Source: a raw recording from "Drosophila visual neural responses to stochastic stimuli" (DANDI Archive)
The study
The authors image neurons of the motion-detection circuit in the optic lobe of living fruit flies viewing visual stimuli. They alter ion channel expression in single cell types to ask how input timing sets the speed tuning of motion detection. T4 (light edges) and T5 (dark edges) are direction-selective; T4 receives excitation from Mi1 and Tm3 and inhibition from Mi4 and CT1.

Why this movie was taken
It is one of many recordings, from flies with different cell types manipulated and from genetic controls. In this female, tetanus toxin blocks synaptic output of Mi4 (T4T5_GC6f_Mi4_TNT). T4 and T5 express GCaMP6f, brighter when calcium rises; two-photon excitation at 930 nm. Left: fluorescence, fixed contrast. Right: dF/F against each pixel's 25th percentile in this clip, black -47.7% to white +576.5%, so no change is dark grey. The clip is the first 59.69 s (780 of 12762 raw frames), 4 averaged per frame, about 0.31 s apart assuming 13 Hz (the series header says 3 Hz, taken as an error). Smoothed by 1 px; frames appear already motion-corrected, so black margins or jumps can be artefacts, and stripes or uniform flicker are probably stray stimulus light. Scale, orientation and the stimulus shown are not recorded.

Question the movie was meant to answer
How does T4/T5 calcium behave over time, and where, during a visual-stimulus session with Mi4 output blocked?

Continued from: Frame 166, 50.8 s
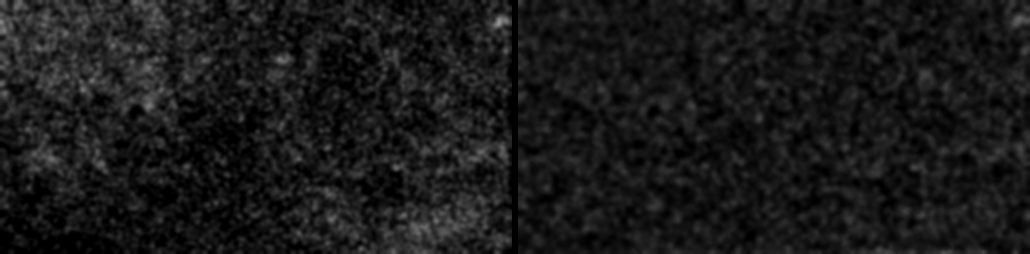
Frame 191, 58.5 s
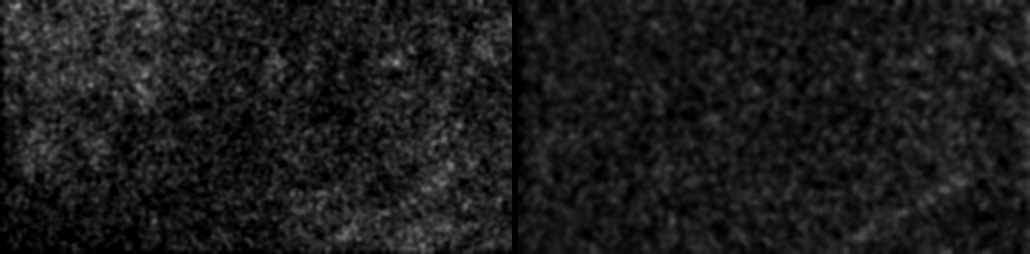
The T4/T5 population stays at rest for most of this interval, with no fifth wave and no strong local transient. The compact corner spot is gone by about 51.4 s, leaving its origin open. This long quiet again suggests that losing Mi4 output does not leave these cells spontaneously active at a level this indicator detects; with no strong drive, calcium stays near baseline. The background is at its dark level here and begins to brighten again from about 57 s.

At 58.2–58.5 s thin strips along the far margin rise weakly in dF/F, with a slight diffuse increase nearby. They lie where faint bands appeared at 9.2–10.2 s, which also accompanied a brightening background before the first wave. The tissue shifts only slightly, so movement alone is a less likely cause than weak activity in these processes early in the stimulus, although a focus change remains possible. The background suggests when light and dark edges pass, but whether losing Mi4 altered the responses still needs the stimulus record and control flies.

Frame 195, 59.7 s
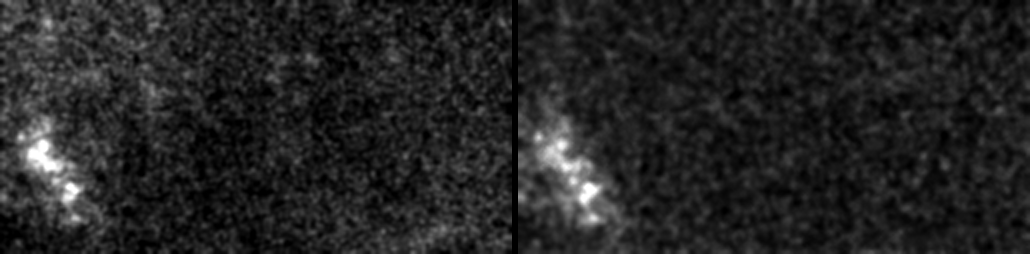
A compact group of T4/T5 processes beside the diffuse patch is strongly activated. It stays near rest through 59.4 s, and by 59.7 s it is a slanted strip of very bright varicosities or dendrites in a dimmer mesh, strong in raw signal too. The rest of the map stays quiet apart from the slow, uniform brightening of the background, which is far too weak to cause the strip. A focus change could add to the rise, since the tissue moves slightly in the preceding frames.

The strip closely matches the one that started the first wave at 11.1 s, in the same place and with the same brightening background, 48.6 s later. These columns are therefore probably being driven again by a light edge entering from that side. The processes where the third wave ended nearby stay quiet. The clip ends before any spread can show whether this is a fifth wave. Strong onset within 0.3 s suggests that excitation of these processes stays fast without Mi4 output, probably in T4.

The thin far-margin strips of 58.5 s have faded without growing, as the similar bands did just before the first wave. Weak activity tied to the start of the stimulus is a better guess than tissue movement.

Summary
T4 and T5 compute motion direction by comparing the timing of inputs from neighbouring points in space, and GCaMP6f reports the calcium that enters when they are excited. With Mi4 output blocked, T4 should lose one inhibitory arm but keep CT1. The population stayed near rest for most of the clip. A local transient peaked near 3.7 s. Then waves crossed the map every 10–12 s, each in about 2.2–2.8 s: two outward, from beside the diffuse patch to the far edge (11.1–14.2 and 23.1–26.2 s), and two inward (32.9–35.7 and 45.2–48.0 s). At 59.7 s the starting strip of the first wave lit up again. A uniform background, probably stray stimulus light, brightened around the first and third waves and dimmed around the second and fourth. The waves therefore probably follow light, dark, light and dark edges, carried mainly by T4, T5, T4 and T5. Same-direction waves shared processes; opposite waves mostly did not. Weak tails followed only the outward waves.

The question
The movie shows when and where calcium changes: narrow fronts recruit neighbouring processes in order, outward or inward, separated by quiet periods such as 36.6–43.1 s. Most groups lose half or more of their signal within about 0.6 s, in probable light-edge waves too, so Mi4 output is not required for fast recovery in at least some cells, probably including T4. Opposite waves used largely separate processes, so direction selectivity has probably not been lost wholesale. There is no sign of sustained spontaneous activity at this sensitivity. The movie cannot say what blocking Mi4 changed: the stimulus is inferred from background light, and T4 and T5 share the indicator. Another Mi4-blocked fly shows outward and inward waves at nearly the same times. Two genetic controls show a broadly similar light schedule but move or image different tissue, so they do not give a fair comparison. Focus shifts, especially around 24.9 s, limit readings of individual processes.

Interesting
1. Weak tails followed both outward waves (to about 18 s and 31 s) with small second rises near 16.9 and 28.6 s, but not the inward ones. They came after a probable light and a probable dark edge, so lost Mi4 inhibition of T4 is a weak explanation; lingering drive or slow clearance at the far edge fits better. Confidence is moderate for the pattern and low for the cause. Test: repeat edges of both polarities and directions in control and Mi4-blocked flies, with stimulus timing recorded.

2. The two outward waves shared over half of their most active area (57%), but the first and third, light edges moving opposite ways, overlapped no more than chance (17%, with 20% expected). Separate lobula plate layers, each shared by T4 and T5 of one preferred direction (PMC5582866), would explain this, suggesting that direction tuning survives without Mi4. Confidence is moderate, because focus differs between waves; the 59.7 s onset matching 11.1 s argues against slow drift. Test: image T4 alone, measuring direction tuning for each varicosity and layer.

3. Some activity stayed local: a cluster at 2.5–7 s, a far-corner site at 21.5–24.3 s that reappeared weakly at 48.9–51.1 s, and faint far-margin bands at 9.2–10.2 and 58.2–58.8 s, each before an outward wave. Their recurrence suggests stimulus-linked activity in other processes, though focus changes could contribute. Confidence is moderate for the cluster and low for the rest. Test: volumetric imaging with small flashes and in darkness, alongside a calcium-insensitive red marker.

